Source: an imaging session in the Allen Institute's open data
# Visual cortex skips a beat when an alert mouse is rewarded

A thirsty mouse watches a picture flash on and off. The picture changes, the mouse licks, and water arrives. About a quarter of a second later the new picture flashes again, onto an open and steady eye. In the patch of primary visual cortex recorded here, that flash is muted. The best-driven neurons give about two fifths of the response they give after an unrewarded change, and the surrounding tissue gives almost none. One flash later the circuit is back at full strength, although the mouse is still drinking.

Most of the same neurons lose a similar part of their response when the mouse sits still and its pupil shrinks. Three stand apart. They answer a picture with a brief, early burst that survives both reward and low arousal, while the neurons that build up more slowly bear the loss. This session suggests that the picture decides which cells respond, and the animal's state decides how much the slower ones contribute.

## The circuit and the experiment

Primary visual cortex receives signals from the eye through the thalamus. Its layer 2/3 excitatory neurons combine that input, relayed largely through layer 4, with excitation from their neighbours, local inhibition and feedback, and pass the result to higher visual areas. They are also exposed to acetylcholine and noradrenaline, whose axons become more active as the pupil widens (Reimer and colleagues, 2016). Pupil size therefore serves as a gauge of arousal.

The Allen Institute imaged 122 of these neurons in one plane, 175 micrometres deep, in a 105-day-old male mouse. The cells made the calcium indicator GCaMP6f, which brightens when they fire. Responses below are percentage rises in fluorescence. A second signal comes from the neuropil, the mesh of axons and dendrites between cell bodies. It pools many excitatory neurons, and its percentages are much smaller than those of a well-driven cell.

One of eight natural pictures appeared for 250 milliseconds every 750 milliseconds, repeating until it was replaced by another. Licking promptly after a change earned water. About one flash in thirty was omitted. The mouse had met these pictures in four earlier sessions. Five minutes of grey screen came before and after the hour-long task, and a short film, shown ten times, ended the session. Responses began within about 65 milliseconds of picture onset throughout the hour.

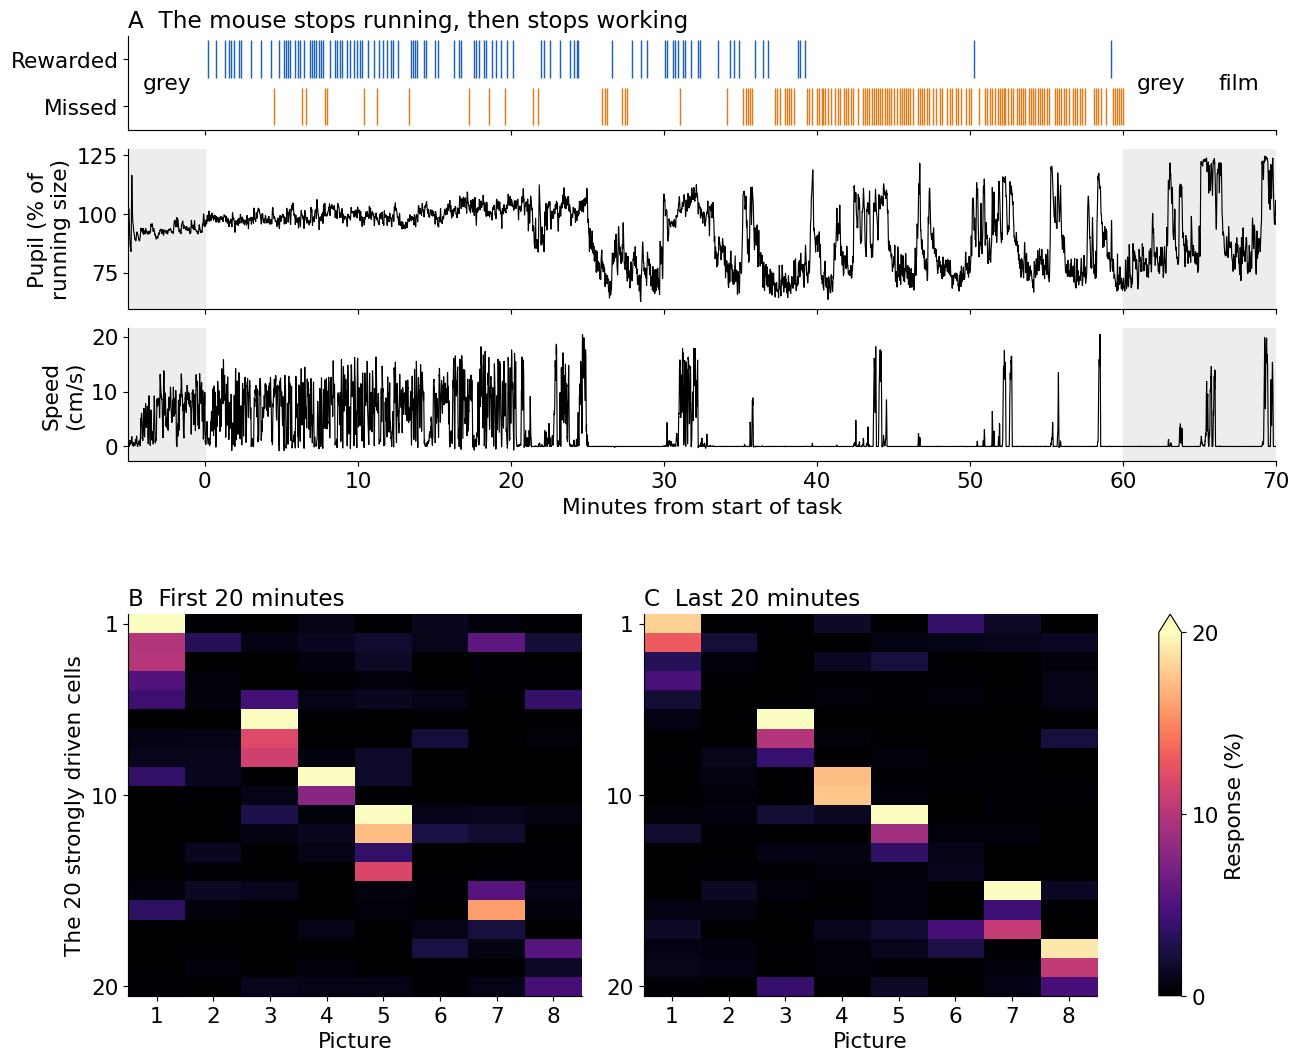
The mouse passed through three phases (panel A). For 25 minutes it ran much of the time and caught 75 of 88 changes. It then mostly sat still, its pupil swinging between wide and narrow, and caught 21 of 34. After minute 37, having drunk about 0.7 millilitres, it caught only 5 of 127. While working, it also licked at about 11% of repeated flashes. These phases allow running, arousal and willingness to work to be partly separated. All measurements below come from this one mouse.

## 1. Twenty cells carry most of the picture code

Of the 122 cells, 83 distinguished the pictures better than chance, but most did so faintly. Only 20 averaged more than a 3% response to repeats of their best picture. These strongly driven cells were sharply selective: the second-best picture typically drew 15% of the best response. Their activity on a single flash identified the picture 61% of the time on held-out trials, against 12.5% by chance. All 122 cells together reached 64%, and the other 102 alone reached 30%.

The 20 differed in timing. Three fast cells peaked about 100 milliseconds into the picture and then faded. The other 17 built up more slowly, most peaking between 200 and 300 milliseconds.

Preferences lasted (panels B and C). Eighteen of the 20 favoured the same picture in the first and last 20 minutes, as did 21 of 27 cells singled out by their early responses alone. Among the 63 faintly selective cells only 20 did, partly because their responses were noisy. Strength was less stable than preference. Even with the late pupil wide, six of the 20 cells had more than doubled their response and six had fallen below half. The tissue drifted during the hour, so some of this may reflect focus.

Some quiet cells had probably not met the right stimulus. The film drew repeatable peaks above 10% from 30 cells, where chance would give about two, and 24 of them lay outside the strongly driven group. The likely basis is a high firing threshold, which lets a cell respond only when a scene closely matches its inputs.

## 2. Reward mutes the next flash

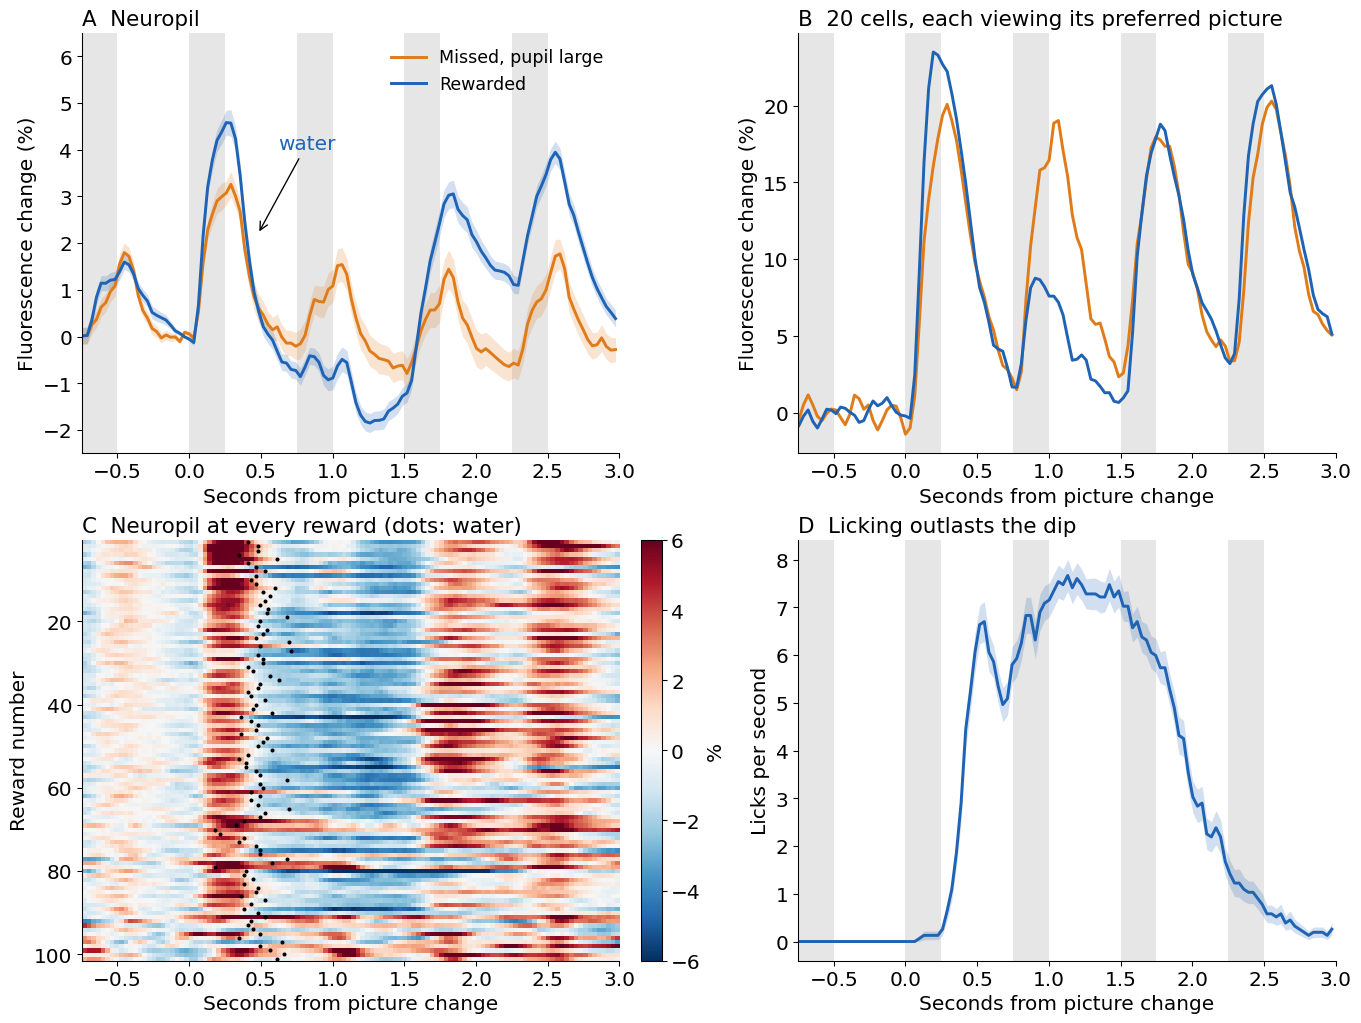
Grey bars mark flashes. Water arrived a median of 0.48 seconds after a detected change. Across 101 rewards, the neuropil rose by 4.1% for the changed picture, by 0.0% for the next flash and by 3.6% for the one after (panel A). The middle value is uncertain by about 0.3 points; only two small ripples on a falling trace remained. After 55 missed changes with a large pupil, the sequence was 2.9%, 1.3% and 1.5%. Misses came mostly later in the hour, but the 13 early ones also lacked the dip. The middle flash was the weakest of the three on 85 of the 94 rewarded trials in which all three were shown (panel C).

Cell bodies did the same (panel B). The strongly driven cells answered their preferred picture with 21%, 5% and 17% after a rewarded change, against 18%, 13% and 13% after a miss. Fifteen of the 20 responded less to the middle flash after reward. The three fast cells kept their early burst, 14% in both cases, while the slower cells reached only 4% instead of 13%. Across all cells, detectable calcium events fell from 3.1 per second before the change to 1.1 during the dip, then rebounded to more than 8.

Several ordinary explanations fall short. Fatigue from the large change response does not fit, because trials with larger change responses had no deeper dip. Braking does not fit either. The dip was complete on 19 trials when the mouse was alert but already still, whereas 54 stops without licking left a normal 1.5% neuropil response. The eye stayed open, and no rapid eye movement was detected during the muted flash.

Licking is the closest rival, but it outlasted the dip (panel D). On 65 trials the tongue worked at about seven licks per second through both later flashes, yet the neuropil gave 0.0% to one and 3.2% to the other. After 269 unrewarded licking bouts the next flash drew 1.6%, or about 1% when licking ran on through it. Most bouts were only about two licks long, so water, swallowing and the start of sustained licking cannot be told apart. Drinking may shift the focus slightly, but that would hardly remove most of one large response and none of the next.

The dip cost the circuit information, but did not blind it. The picture could be identified on about 40% of the muted flashes, well above chance but below the roughly 60% after misses and 70% one flash later.

Electrode recordings in the same task found that 86% of reward-modulated neurons in primary visual cortex were suppressed, though that study could not separate reward from licking ("Reward coding across mouse visual cortical areas", 2026). The present session adds that the suppression can end within about a second, shortly before drinking does. Eye movements probably swell the rebound: on 26 large-pupil rewards the eye jumped as the dip ended, and the neuropil then gave 5.5%, against 3.3% with a steady eye. The remainder may be recovery from adaptation. In the alert mouse, a flash that followed a real omission drew a similar 3.0% against the usual 1.4%, so the muted flash may have given the circuit a comparable rest.

## 3. The dip depends on the state that reward interrupts

Reward moved the pupil in opposite directions depending on where it started. On 86 trials that began with a large pupil, the pupil briefly narrowed by 4.6%, compared with 1.7% after misses, and neuropil fluorescence sank 2.3% below its earlier level. On 15 trials that began with a small pupil, the pupil widened by 10%, compared with 1% after misses, and the neuropil rose by 1.0%. On those few trials the strongly driven cells answered the next flash about as well as after a miss in the same state. Among large-pupil trials, constriction barely predicted the dip (rank correlation 0.2).

One guess is that an alert mouse holds its cortex in a responsive state while waiting for a change, and that obtaining water briefly releases that state. A drowsy mouse is instead roused by the event. Another is that reward recruits inhibition directly. Reward is known to activate VIP interneurons across the cortex (Szadai and colleagues, 2022), but these are usually thought to free excitatory cells from inhibition, which would fit the rebound better than the dip. Neither interneurons nor modulatory axons were recorded here. The small-pupil rewards came mostly late, but fading thirst alone is an unlikely explanation, because the 12 large-pupil rewards after minute 25 still lowered the neuropil by 2.2%.

## 4. Low arousal spares three fast cells and weakens the slower ones

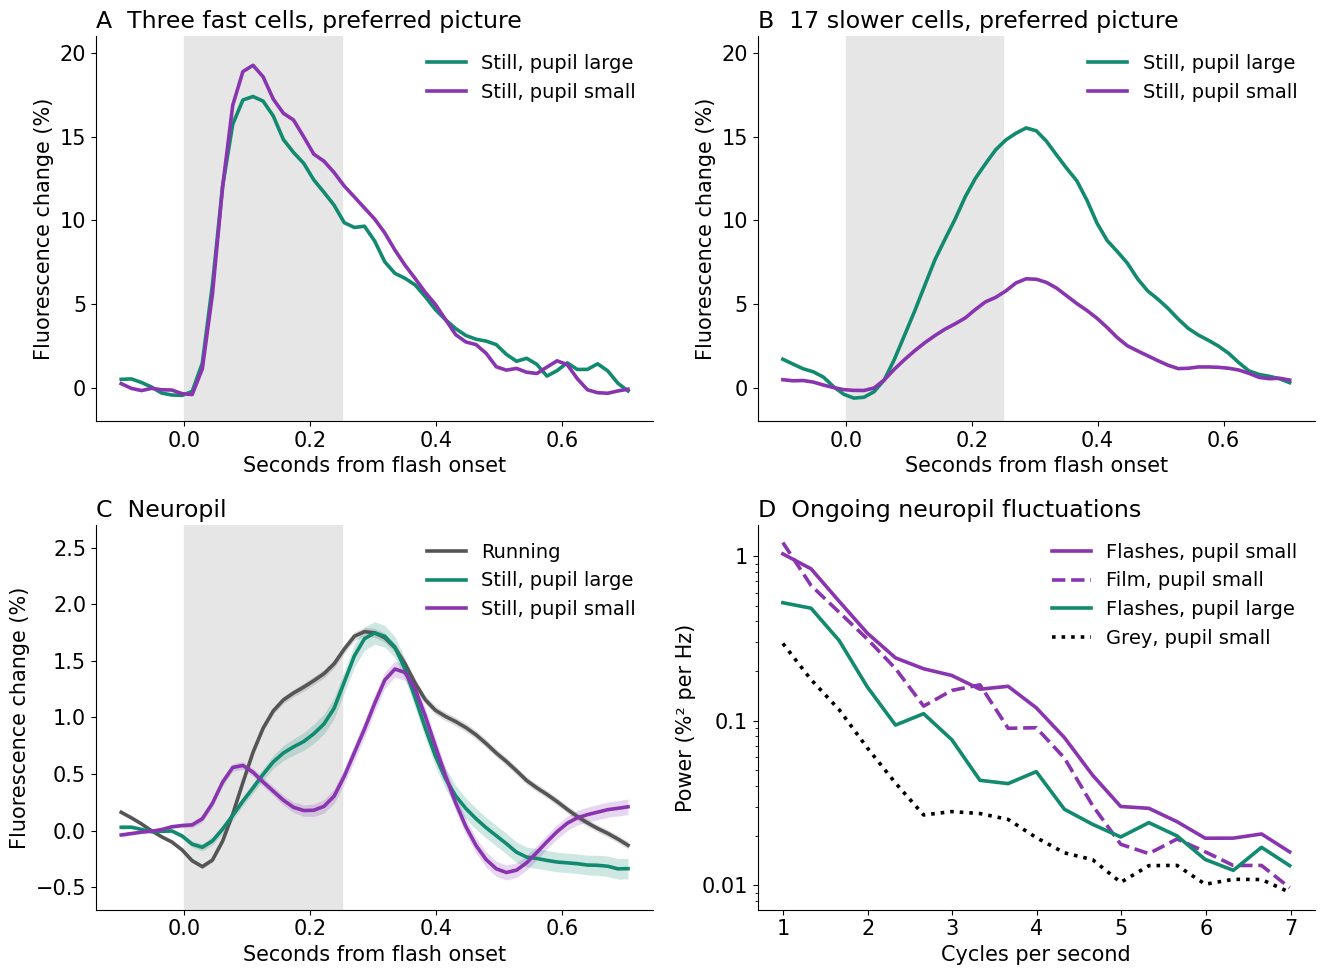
After minute 25, the stationary mouse supplied about 1,100 repeated flashes with a small pupil and 400 with a large one. The pupil was typically a quarter narrower in the first set. The two sets were interleaved, centred on minutes 40 and 43, so slow drift is unlikely to separate them.

The three fast cells were hardly affected, peaking at 19% with a small pupil and 17% with a large one (panel A). The 17 slower cells were weaker from the start (panel B). They had reached 2% instead of 4% at 100 milliseconds, and averaged 6% instead of 14% between 200 and 350 milliseconds, when all 17 were lower. The division may be a matter of degree: the earlier a cell's response, the better it survived (rank correlation 0.7). Running added nothing evident to the later response beyond what a large pupil already gave. Picture identification was 48% with a small pupil, 68% with a large one and 72% during running. The gap narrowed to 52% against 61% when each stationary state was read by its own rules.

In the neuropil the response changed shape (panel C). The aroused circuit climbed throughout the picture. The unaroused circuit gave a brief peak near 100 milliseconds, fell back almost to baseline with the picture still on the screen, and peaked again at about 330 milliseconds, just after it vanished. The difference between states held whether or not the mouse was still licking for water, and when gaze direction was similar. A small pupil admits less light, which may contribute, although the fast cells lost nothing.

The unaroused circuit also fluctuated more, beyond its average response to each flash and a steady ripple that probably came from the instrument (panel D). Power at 3 to 5 cycles per second was about 2.5 times that with a large pupil, forming a broad shoulder without a sharp peak, and slower fluctuations nearly doubled too. The shoulder depended on having something to look at: it was nearly as strong during the film, but more than four times weaker on a grey screen at a similar pupil size.

Other work has found visually evoked 3 to 5 hertz oscillations that reduce the responsiveness of mouse cortical neurons (Einstein and colleagues, 2017), and has tied this rhythm to the loop between thalamus and cortex (Nestvogel and McCormick, 2022). One guess is that the fast cells follow the first volley from the thalamus, which arrives in either state, while the slower cells need sustained excitation that a pause in the loop interrupts. The flash after reward also showed two small peaks, which hints at a shared mechanism. However, the second peak may simply answer the picture's disappearance, since the aroused circuit peaked at nearly the same moment.

## 5. A new picture breaks through even when the mouse has quit

As expected in this task, changes outdid repeats: 18% against 11% in the strongly driven cells, and 3.2% against 1.1% in the neuropil. About a dozen cells responded mainly to the first appearance of one picture. On held-out trials they gave 8.2% to that first flash, 1.6% to its later repeats and 0.5% to changes to other pictures. They therefore reported a particular picture's arrival, as would follow if the synapses carrying it weakened quickly with use.

Changes still stood out at low arousal. Late in the picture, the neuropil signal for repeats was 0.8% with a large pupil and 0.2% with a small one. For changes it was 2.8% and 2.2%. The later response of the strongly driven cells fell from 14% to 7% for repeats and from 16% to 11% for changes. Low arousal thus took a similar amount from both. A new picture stayed prominent because it brought extra drive.

The cells also kept reporting changes that the mouse ignored. They identified the new picture on 75% of late misses, compared with 83% of rewarded changes. The larger neuropil response on rewarded trials was no longer reliable once time in the session, picture and state were allowed for. Arousal did not restore the behaviour: after minute 37 the mouse ignored 31 of 32 changes that arrived with its pupil wide, whereas earlier it had caught 10 of 17 with its pupil narrow. The decision to stop, presumably from satiety, was most likely made elsewhere in the brain.

## 6. The cells that answer omissions are also busy on a blank screen

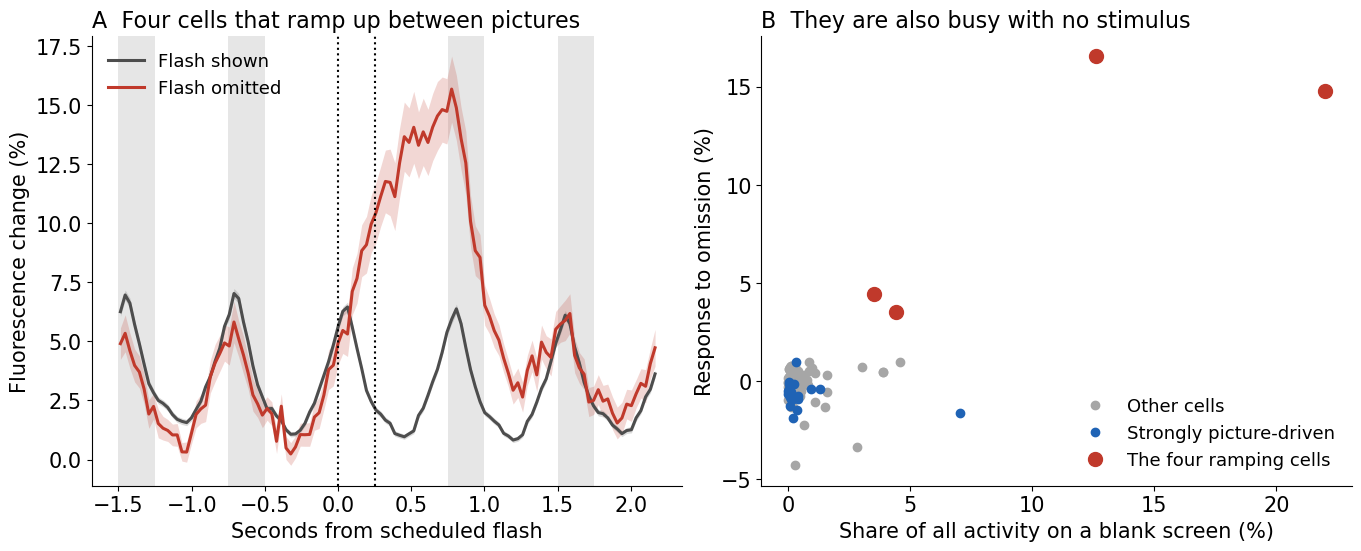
Only four cells responded substantially to the 166 omitted flashes, two by about 15% and two by about 4%. None belonged to the strongly driven group. On average these cells climbed during each grey interval and were cut off by the picture. When the picture failed to come, they kept climbing until the next one (panel A).

This could look like a signal of violated expectation, but the same four ranked first, second, fifth and eighth in activity during the long grey periods, when no flash was due. Together they produced 43% of all detected activity there (panel B). The simplest account is that pictures inhibit them and grey releases them. Omissions drove them about 2.5 times harder than steady grey, so rebound or expectation may add to this. Similar ramps are common in VIP interneurons viewing familiar pictures and rare in excitatory cells (Garrett and colleagues, 2020).

The neuropil's answer to an omission depended on state. It rose by 1.4% with a small pupil, stayed flat in the still, aroused mouse, and fell by 0.6% during running. The rise may be recovery from the trough that each flash leaves in the unaroused circuit. An apparent surprise signal could therefore come and go with arousal alone.

## 7. Activity without pictures shows no sign of the picture code

On the grey screen the strongly driven cells fell from 3.5 to 1.1 detectable events per minute, while the remaining cells changed little, from 1.8 to 1.5. Apart from the neuropil signal they shared, cell bodies were nearly independent, with an average pairwise correlation of 0.01. Pairs with similar picture preferences were no more likely to fluctuate together. Pairs that shared trial-to-trial fluctuations in the task did retain a faint trace of that coupling (correlation about 0.1, above shuffled values). The typical strongly driven cell gave only about four events in these ten minutes, so occasional reactivation of the picture groups could have been missed.

Eye movements were one source of shared activity. The eye jumped about eight times a minute when the pupil was large and 1.5 times when it was small. A jump on the grey screen was followed by a 1.2% rise in the neuropil, with no measurable rise in the average cell body. A jump during a picture added 2.3% to the neuropil and also recruited cell bodies. The pupil widened at the same moments. Each jump probably brings a diffuse arousal or movement signal, which makes these cells fire mainly when a picture also shifts across the retina.

## What remains open

In this patch of cortex, which picture a strongly driven cell preferred was stable, while the response of the slower cells varied about threefold with arousal and reward. Whether the reward dip and the low-arousal loss share a cause is unresolved, as is whether either begins in cortex or is inherited from the thalamus. Withholding water after some correct licks, while recording the thalamus and local interneurons, would help separate these possibilities.

